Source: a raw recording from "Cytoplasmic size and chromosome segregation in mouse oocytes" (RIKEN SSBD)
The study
The authors artificially halve or double the cytoplasm of mouse oocytes, film them in meiosis I alongside controls, and ask how cytoplasmic size relates to spindle function and chromosome segregation.

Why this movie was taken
It is one of many recordings made to compare oocytes of different cytoplasmic size. Whether this one is halved, doubled or control was not recorded, nor was the stage at the first frame. Nobody chose it for what it shows, so it may be uneventful. Left panel: confocal fluorescence, maximum projection of 11 planes 4 µm apart; green (EGFP) is probably spindle microtubules and magenta (mCherry) probably chromosomes, both inferred. Right panel: transmitted light, middle plane only. 162 frames about 5.17 min apart, 0 to 831.9 min; 0.119 µm per pixel, field 53 µm. Thirty frames are missing and black. Whole-field jumps are probably microscope re-centring. Images are smoothed, gamma 0.8, with fixed contrast per channel; a weak channel may show mostly background, and bleaching is uncorrected.

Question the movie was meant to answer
How do the spindle and chromosomes of an oocyte in this size comparison behave over time in meiosis I?

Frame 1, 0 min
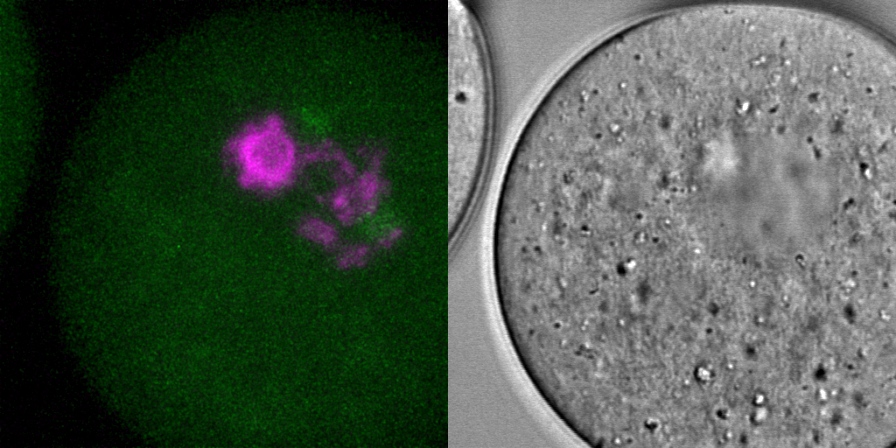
This mouse oocyte is entering meiosis I, and it appears to be at or just past germinal vesicle breakdown, when the nuclear envelope opens and chromosomes meet cytoplasmic microtubules. In transmitted light a granule-poor zone still marks where the nucleus lay, with no sharp envelope around it. Within it, the chromatin has condensed into clumps spread over roughly 20 µm. The brightest chromatin forms a ring about 8 µm across, probably chromosomes still wrapped around the nucleolus. Tubulin, if that is the EGFP label, is mostly diffuse through the cytoplasm, with only faint patches beside the chromosomes that may be the first microtubule nucleation. No spindle exists yet.

Mouse oocytes lack centrioles. In other work, microtubules grow near chromosomes and from many acentriolar organizing centres, then sort into a bipolar spindle over hours. Bivalents align, the spindle moves to the cortex, and homologues separate as a small polar body is extruded.

Cytoplasmic volume sets the supply of spindle components and the dilution of nuclear factors, so the study asks whether it alters spindle assembly, checkpoint stringency and segregation accuracy. The curvature of the cell edge fits a diameter near 58 µm, small for an intact oocyte and compatible with halving, but this does not establish the condition.

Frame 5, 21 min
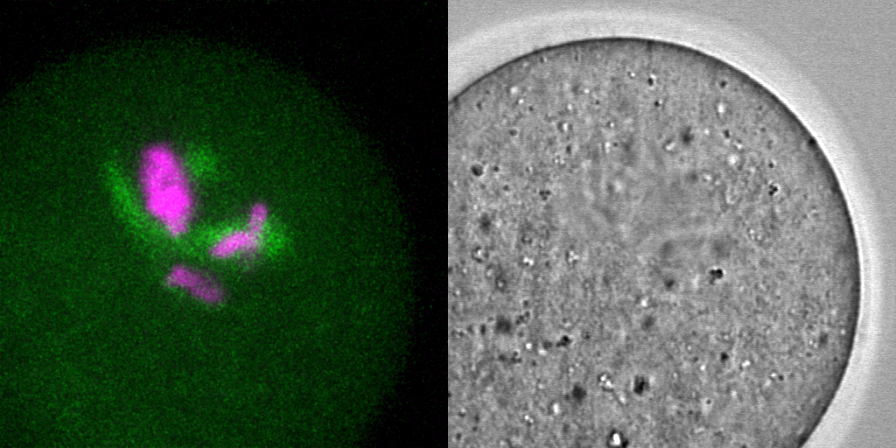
The oocyte has passed from nuclear breakdown into early spindle assembly. By 16 min the chromatin ring has collapsed into one solid, elongated clump about 11 µm long. The pale spot inside the ring in transmitted light is also gone, which supports the earlier guess that the chromosomes were wrapped around a nucleolus, now disassembled. The looser chromatin has compacted into two short bars, probably groups of bivalents condensing under rising CDK1 activity. The granule-poor nuclear zone has largely lost its contrast as cytoplasm mixes in.

Microtubules follow: still weak at 16 min, they strengthen by 21 min into a curved band along the large clump and a brighter cloud around one smaller group. The other small group has little signal. Such local growth would fit chromatin-driven (RanGTP) nucleation plus acentriolar organizing centres, though neither is labelled here. The chromosome groups remain separate, and the microtubules have no common axis or poles yet.

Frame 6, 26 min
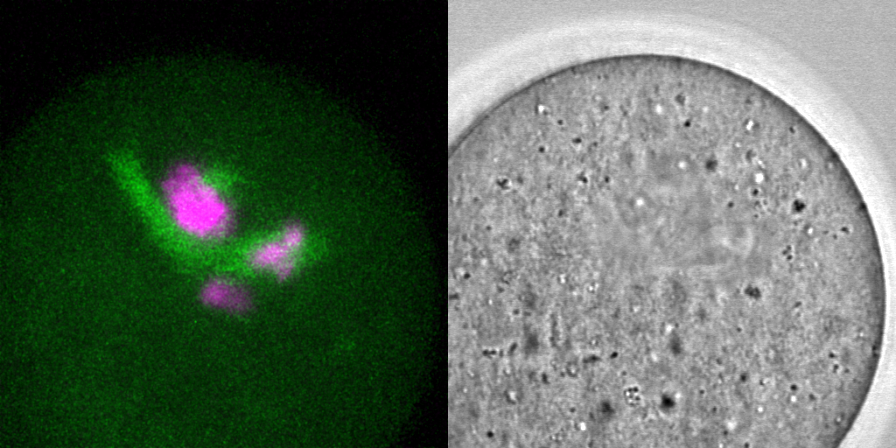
The oocyte's separate microtubule arrays are now growing into one another. The band beside the large chromosome clump has thickened and lengthened, and it runs into the array around one smaller group, making a continuous bent bundle roughly 30 µm along its curve. Because this is a projection, some of that continuity could be overlap at different depths. Rising polymer suggests nucleation is still outpacing loss, and bundling by crosslinkers and motors is a probable reason for the merging.

The large clump has shortened and rounded slightly, probably through further condensation or a turn in depth. The three chromosome groups have not come closer together: their spacing is nearly unchanged once the shift of the whole cell is discounted. Microtubules are therefore linking up before they visibly gather the chromosomes. The third, dimmer group still has little signal of its own and lies just off the bundle. The bundle flanks the chromosomes rather than enclosing them, with no bipolar axis yet.

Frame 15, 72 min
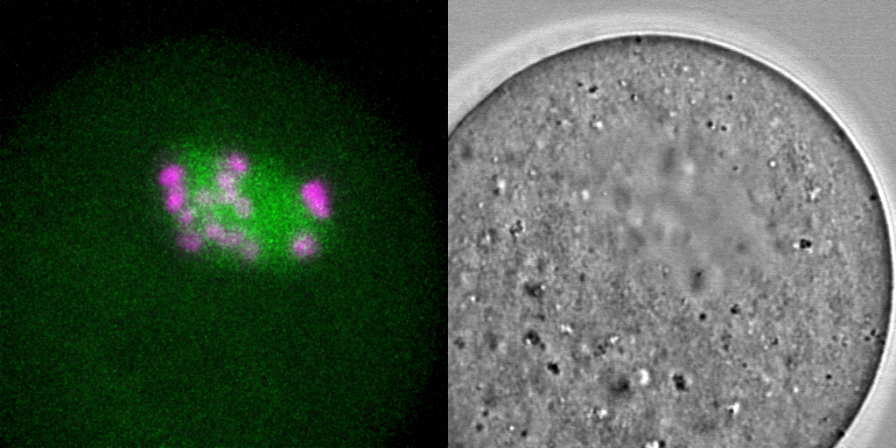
The oocyte has turned its bent bundle into a compact microtubule mass, about 20 by 15 µm, and its chromatin clumps are coming apart. The large clump is already looser at 31 min. By 52 min, after a gap in the record, the bundle is gone, the large clump is lobed, and the third group is no longer separate, probably having joined it. A diffuse microtubule extension toward the nearby cortex remains until about 57 min, then is drawn in or lost as the mass rounds up and brightens.

From 57 to 72 min the chromatin resolves into small bodies, probably single or paired bivalents, and the opposite group splits in two. Many sit at the edge of the mass; those apparently inside could lie on its upper or lower surface. This resembles the microtubule-ball stage described in other mouse oocytes, where growing microtubules, probably with chromokinesins, push chromosome arms outward. Chromosomes at the two ends are therefore not segregating homologues: there are no clear poles or metaphase plate yet.

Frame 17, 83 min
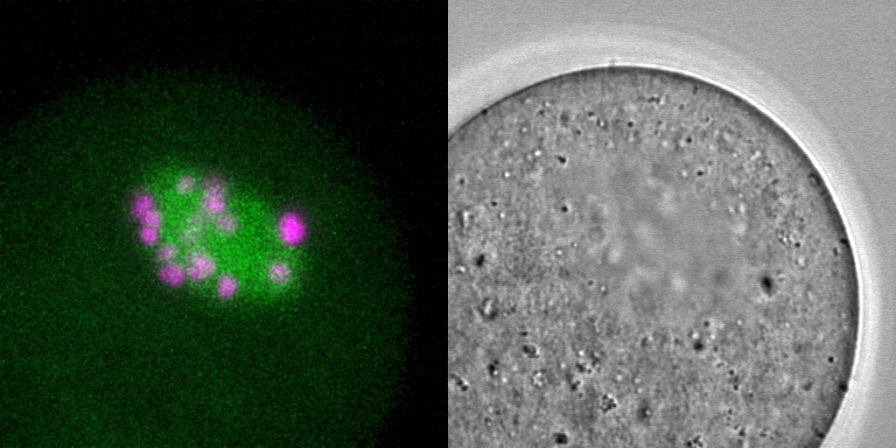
The oocyte is still close to the microtubule-ball stage, and its bivalents continue to individualize and spread over the ball. At the end with most chromatin, a separate body appears at the rim by 78 min and lies about 3 µm from its neighbour by 83 min. The chain at the outer edge resolves into three beads, and another body sharpens at the side of the ball. About a dozen bodies can be told apart, fewer than the 20 bivalents expected in a mouse oocyte, so several must still overlap or touch. Chromokinesin-driven pushing along growing microtubules is still the likeliest cause, though movement in depth could also bring bodies into view.

The microtubule mass holds its brightness, so the fast rise in polymer has slowed, but it begins to lengthen, from about 22 µm at 72 to 78 min to about 23.5 µm at 83 min. This may be the first step out of the ball toward a bipolar array, although the change is small. The bright chromatin body at the opposite end has gone from elongated to rounder, through compaction or turning. The ball moves with the whole cell rather than toward the cortex, and has no defined poles or plate.

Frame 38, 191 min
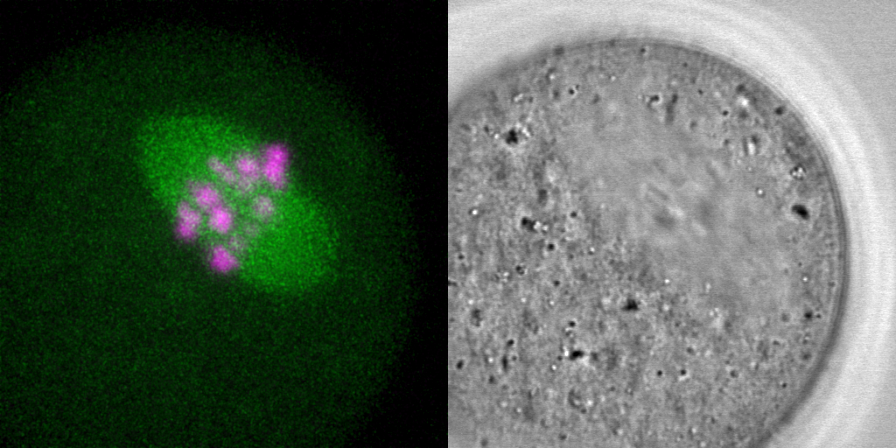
The oocyte has made its microtubule ball bipolar, then begun gathering its bivalents at the equator. Elongation comes first and fast: the array goes from about 23.5 to 30 µm long by 103 min, changes little afterward, and keeps broad ends. In other mouse oocytes kinesin-5 drives this step by sliding antiparallel microtubules and sorting the acentriolar organizing centres, probably here too.

Congression is slower. Bivalents still sit near both ends at 119 min; the polar stragglers are gone from those positions by 155 min, and by 176 to 191 min all resolved chromatin lies in a loose central band, about 9 µm deep along the axis. Several bodies look stretched along that axis, which would fit homologous kinetochores being pulled toward opposite poles, but two touching bivalents could look the same.

The band is still uneven and reaches the spindle's flanks, so this is prometaphase. The spindle lies roughly parallel to the nearest cortex, and in projection its centre stays about 18 µm from the cell edge. From about 114 min, however, the cell's rim loses focus while the bivalents remain visible in the same transmitted-light plane, so the spindle may be leaving the oocyte's widest plane. Migration in depth and rolling of the oocyte cannot be told apart.

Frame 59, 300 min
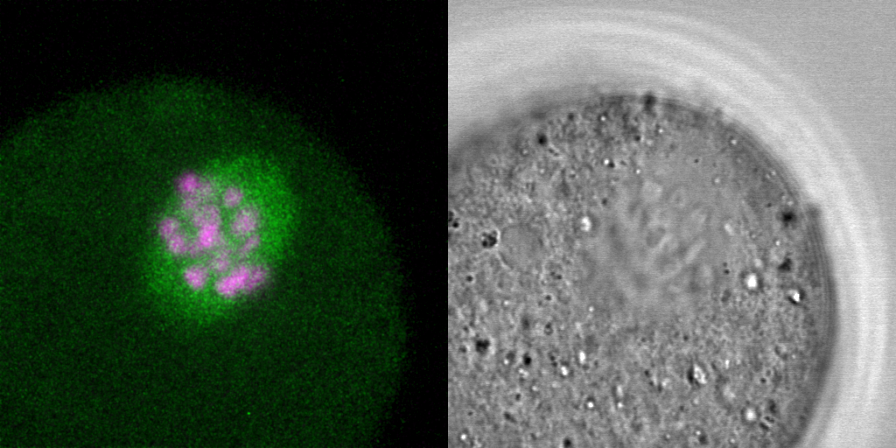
The oocyte first tightens its bivalents into a near-metaphase plate while its spindle shortens, and the spindle then turns. By 227 min the chromatin band has narrowed from about 9 to 6 µm along the axis, as expected when paired kinetochores balance opposing pulls. From 227 to 264 min the spindle axis swings by very roughly 80°, from lying along the nearest cortex to pointing toward it. At 264 min several bodies are elongated along the new axis, which strengthens the earlier reading of stretched, probably bioriented bivalents.

The microtubule array shortens gradually, from about 29 µm at 191 min to 26 µm at 227 min, when the plate is seen edge-on, and 23 µm by 264 min. Most of this is therefore probably real, as poles and kinetochore fibres mature. By 279 to 300 min the chromosomes spread over a patch about 12 by 14 µm with hardly any further shortening. A modest tilt in depth could show the plate partly face-on without costing much length; a true loosening of alignment cannot be excluded in projection.

Spindle turning and rotation of the whole oocyte are hard to separate. The rim is now well out of focus in the plane where bivalents are sharp, so the spindle lies off the oocyte's widest plane and its distance to the cortex in depth is unknown. No homologue separation or polar body is visible.

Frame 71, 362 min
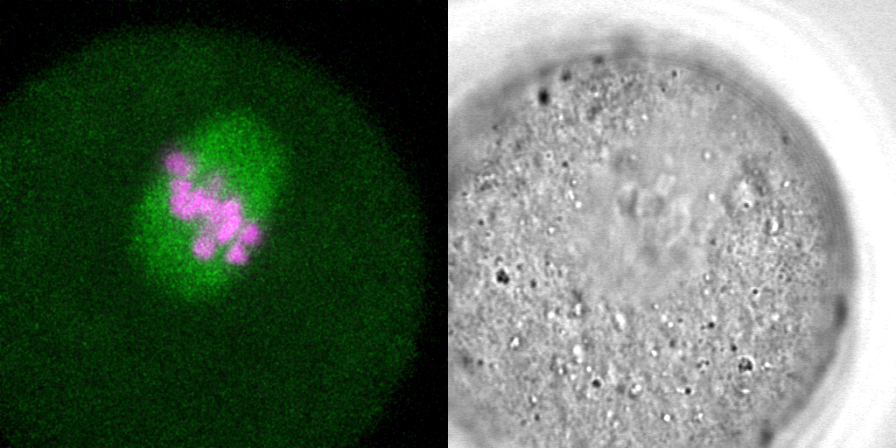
The oocyte returns to a clear edge-on metaphase plate with its bivalents still paired across the spindle equator. The chromosomes are still spread at 310 min, draw in by 315 to 320 min, and by 341 to 362 min form a band about 6 µm deep and 14 µm wide across the spindle. This quick return favours the earlier reading that the spindle had tilted in depth; spreading followed by realignment is less likely but not excluded.

The spindle stays about 24 µm long, although the plate is edge-on again. Tilt therefore explains little of the earlier shortening, and the array has settled at a shorter metaphase length.

One pole points toward the nearest visible cortex, roughly 9 µm away in projection, and granule-poor cytoplasm extends between them. The plate has not approached that edge; it lies further from it, about 21 µm against 17 µm at 300 min. The bivalents are sharp in transmitted light while the rim is blurred, so any approach to the cortex is more likely in depth, by actin-driven migration or by the oocyte rolling. Homologues have not separated and no polar body protrudes. An active checkpoint or still-insufficient APC/C activity could be holding the oocyte here; neither is visible.

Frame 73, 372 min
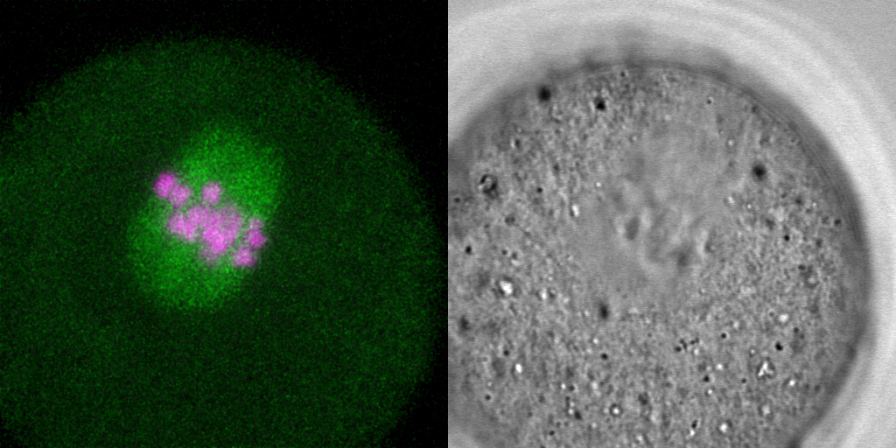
The oocyte holds its metaphase-like arrangement while single bivalents shift about within the plate. The clearest change is one body on the cortical side: it is only a faint bump against the plate at 362 min, but by 372 min it stands apart, about 4 µm from the centre of the main chromatin mass. It may be a bivalent whose opposing kinetochore pulls are briefly unbalanced, or one brought into view by a slight spindle turn. Because it is a single body with no matching set moving toward the other pole, this is not homologue separation.

At 367 min transmitted light shows several rod-like chromosomes side by side, roughly parallel to the spindle axis. This supports the earlier reading of stretched, bioriented bivalents.

The spindle remains about 23 µm long and broad-ended, and once whole-cell drift is discounted it has not moved closer to the cortex. No polar body protrudes, so anaphase I has not visibly begun.

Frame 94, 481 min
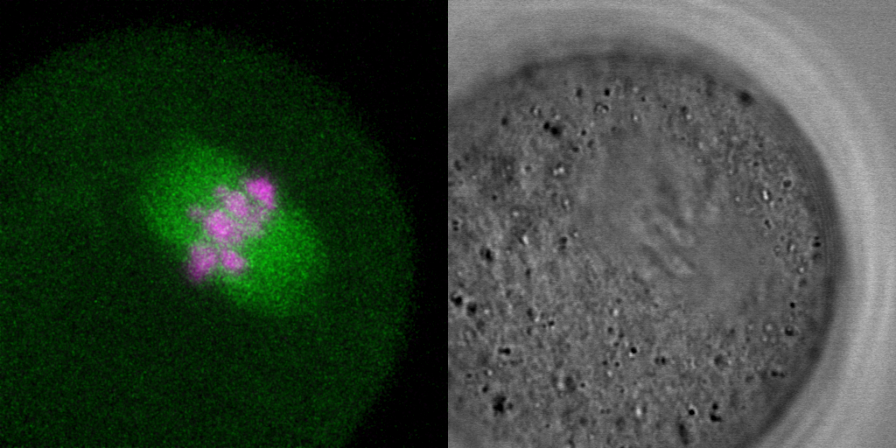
The oocyte stays in metaphase I while its whole spindle swings round. The axis barely moves until 408 min, then rotates by about 75° by 481 min in two bursts, about 30° by 429 min and about 40° after 450 min, with little turning between, and the chromosome plate turns with it. Such coherent turning points to forces acting on the spindle as a unit, probably from cytoplasmic actin, or to the oocyte rotating in its zona; granules cannot be followed well enough to tell. In projection the plate stays about 20 to 23 µm from the cell edge, but with the rim out of focus its distance to the cortex in depth is unknown.

Individual bivalents still shift. The cortical-side body lies back near the main mass by about 377 min. A different one, at the plate's flank, stands off from about 382 min, is clearly isolated at 403 to 413 min, and is back beside the plate by 429 min. Such excursions of roughly half an hour would fit temporary force imbalances, although turning in depth could contribute. At 481 min parallel rods lie along the new axis, supporting stretched, bioriented bivalents.

The spindle keeps nearly the same length, about 24 to 25 µm. With no separating chromosome sets or polar body, anaphase has not begun.

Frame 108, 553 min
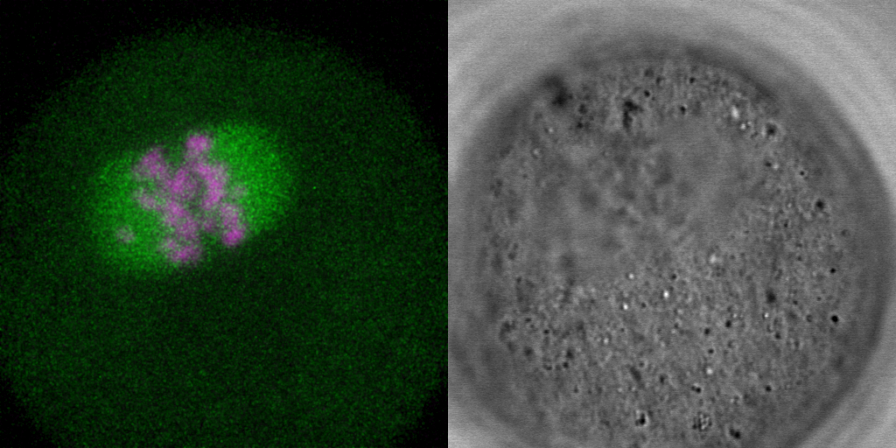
The oocyte has most likely entered anaphase I between 548 and 553 min, within a single imaging step. Until then it holds metaphase: the spindle swings about 50° further, mostly by 506 min, and the bivalents draw into their tightest plate of meiosis I at 548 min, about 5 µm deep, as expected once nearly all are under balanced tension. By 553 min the plate has opened into two irregular bands about 5 µm apart along the spindle axis, with more numerous, dimmer bodies. This is what separating homologues would look like once APC/C activates separase, which cuts arm cohesin; neither protein is labelled here. A tilt could also spread the chromatin, but the spindle lengthens at the same time, from about 24 to 26 µm, so separation is likelier.

One faint body already lies about 5 µm off the plate toward one pole at 548 min, and a small body lies several micrometres poleward of its band on the same side at 553 min. If they are the same, this was probably a misaligned chromosome before the split rather than a fast-moving homologue; its segregation cannot be judged.

The chromosomes lie about 20 µm from the visible rim, but the rim is out of focus in their plane, so cortex above or below may be much closer. No polar body protrudes.

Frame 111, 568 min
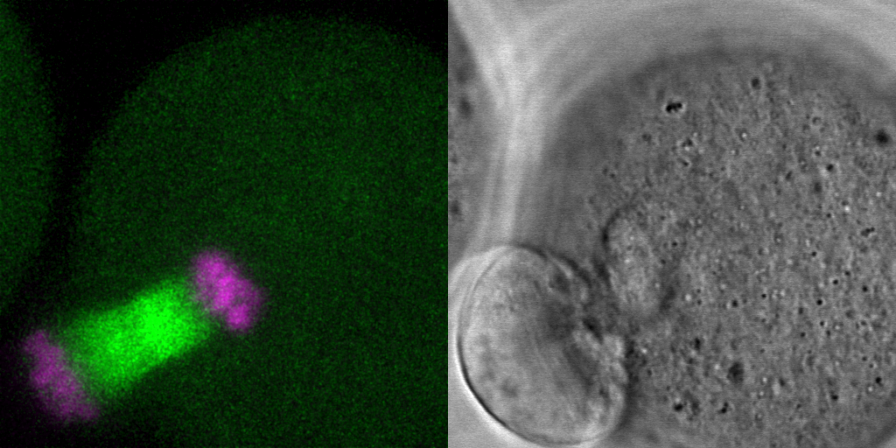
The oocyte carries out anaphase I and extrudes a polar body within about 15 minutes, confirming the homologue separation suspected at 553 min. The chromosome sets move from about 5 to 16 µm apart by 558 min, then to about 20 and 22 µm, so most movement comes first. No chromatin is seen lagging between them. The small poleward body remains on the outer side at 558 min, then is no longer distinct; its partner is unresolved.

By 558 min two granule-poor bulges flank a cleft across the spindle, both sharp in the plane of the chromosomes, so the spindle must have lain close to cortex in depth. The outer one becomes a polar body about 20 by 24 µm, while the inner one shrinks back. That width is roughly 35 to 40% of the oocyte's diameter, no more than the 41 to 43% reported for control mouse oocytes (PMC7341875), so the division stays ordinarily unequal. Chromatin signals probably drove both bulges through actomyosin. In other mouse oocytes, a spindle lying obliquely at the cortex can anchor one pole and migrate outward after anaphase onset (PMC6168559), which would fit one bulge winning here.

Microtubules disappear beyond the chromosomes and concentrate between them, brightest at the neck by 568 min, as expected of a central spindle compacted by the furrow. Complete abscission is not shown.

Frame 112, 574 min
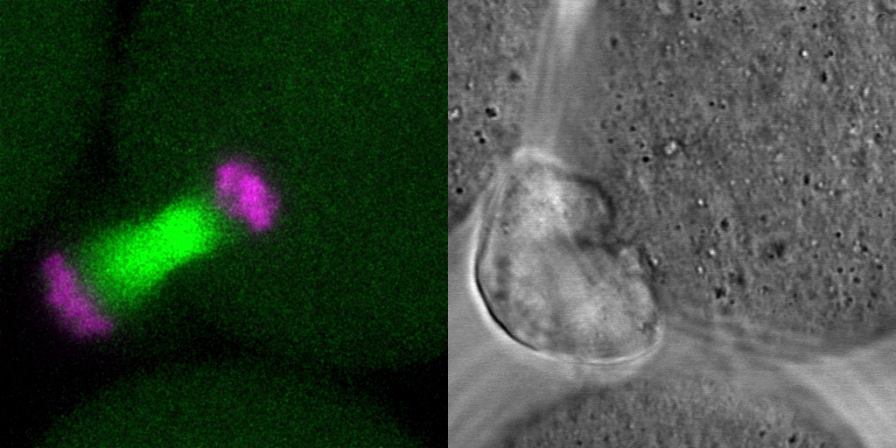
The oocyte is moving from anaphase I into telophase, with chromosome movement nearly finished and the cleft tightening on the central spindle. The two homologue sets are now about 24 µm apart, only 1 to 2 µm more than in the previous frame, against roughly 11 µm in the first step of anaphase. Each set has compacted into a smoother bar with single chromosomes no longer distinguishable, and no chromatin lags between them, although one displaced chromosome within a bar could go unnoticed.

The microtubules narrow into a waisted bundle, brightest beside the notch between oocyte and polar body and fading further near the oocyte's chromosomes. This fits antiparallel overlaps being bundled, probably by PRC1 and centralspindlin, as the actomyosin ring squeezes them.

The inner granule-poor bulge is no longer visible, leaving one set in the oocyte and one in the polar body. Microtubules still run through the neck, so abscission is not shown.

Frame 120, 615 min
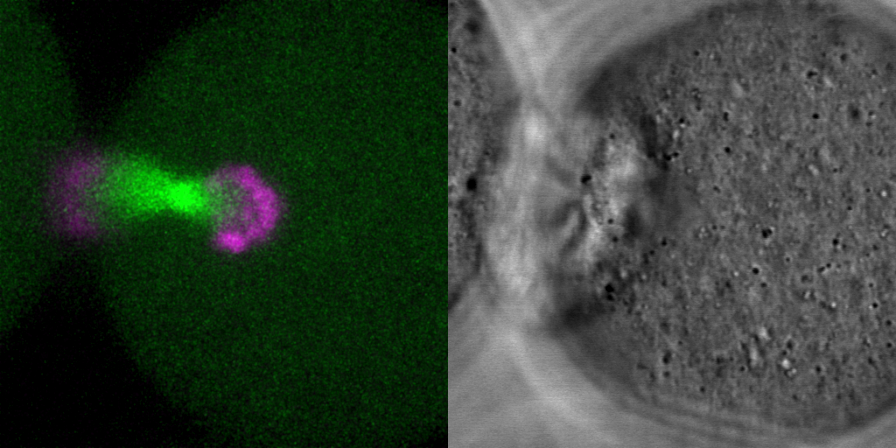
The oocyte is in telophase I, and its furrow is squeezing the central spindle toward a midbody. The microtubule bundle narrows at the neck from roughly 6 to 3 µm and is clearly hourglass-shaped by 610 to 615 min, brightest at the waist. This is what actomyosin constriction of bundled antiparallel overlaps would produce. The waist stays nearer the oocyte's chromosomes, matching the unequal division. Microtubules still cross it, so abscission is not shown.

The homologue sets creep to their widest, about 25 µm, at 584 min, which ends anaphase movement. The projected gap then falls to about 19 to 20 µm by 605 to 615 min. Meanwhile the polar-body set dims and blurs, and at 594 min the polar body's outline has left the middle plane. The division axis has therefore probably tilted in depth, so this need not mean the sets are returning.

The oocyte's set opens from a bar into a horseshoe facing the midzone. Tilt may expose chromosomes arranged around the old spindle pole, though real rearrangement is possible. They remain condensed, as expected without an interphase before meiosis II; no new spindle is evident.

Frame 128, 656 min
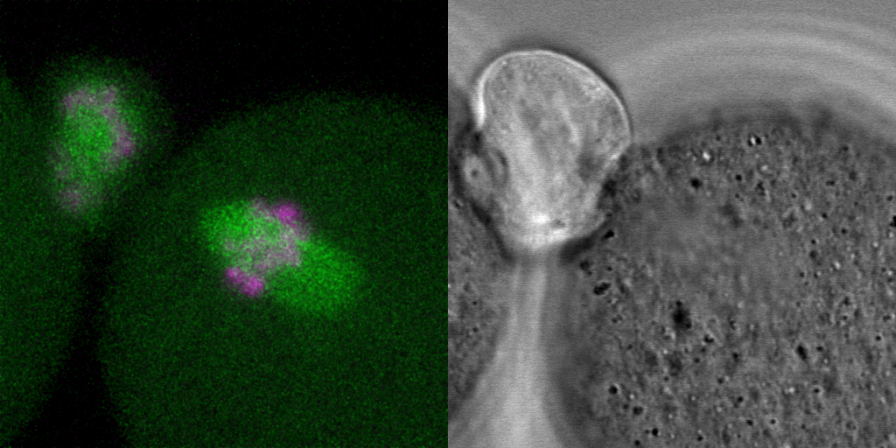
The oocyte ends telophase I and goes straight on to build a meiosis II spindle. The central-spindle waist is thinner and dimmer at 630 min, and the bridge is broken by 636 min, so its microtubules have disassembled or been severed. Membrane abscission itself cannot be seen.

New microtubules are already filling the oocyte's chromosome horseshoe at 630 min. By 641 min they form a ball about 10 µm across, ringed by chromosomes, and by 651 to 656 min a bipolar spindle about 20 to 22 µm long with chromosomes in a loose central band. This favours real rearrangement of the horseshoe, rather than tilt alone. Bipolarity comes within 10 to 15 minutes, faster than in meiosis I, probably because CDK1 activity rebounds and components already lie near the chromosomes. Two clumps at the spindle's flanks suggest alignment is unfinished.

The polar body's chromosomes also spread around a microtubule mass, so its cytoplasm probably remains meiotically active, but no clear bipolar spindle forms there.

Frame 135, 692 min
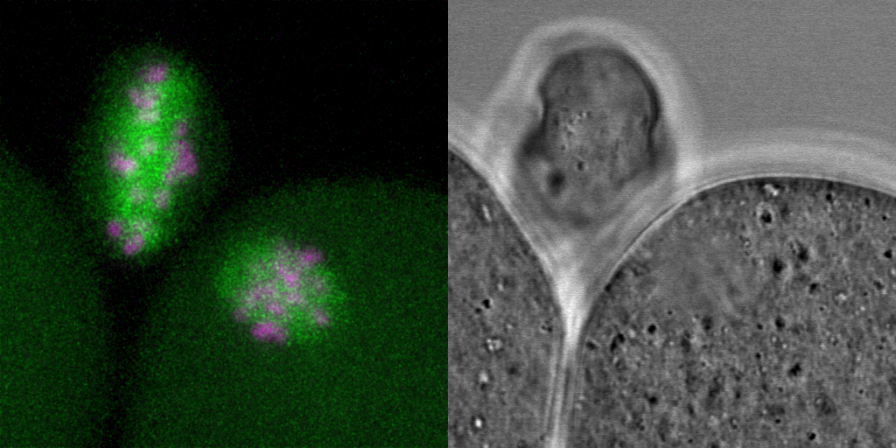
The polar body is now building a spindle-like array of its own, while the oocyte's meiosis II spindle most likely turns to point in depth. The polar body's microtubules brighten steadily from 656 to 677 min while the mass is still short and broad; then, across a one-frame gap, it becomes an elongated array, about 22 to 24 by 10 µm at 687 to 692 min. This updates the 656 min note, although the poles remain blunt. The polar body's focus changed over the same gap, so some of the lengthening may be optical. About a dozen chromatin bodies are scattered along the array and at both ends, so there is no plate. The polar body probably inherited enough tubulin and CDK1 activity for assembly, with elongation outrunning congression as in meiosis I.

The oocyte's spindle shortens in projection from about 21 to 16 µm, mostly from 667 to 672 min, as its chromosomes spread into a rounded patch. An end-on view explains both changes better than disassembly, but alignment cannot be judged. Anaphase II is not evident.

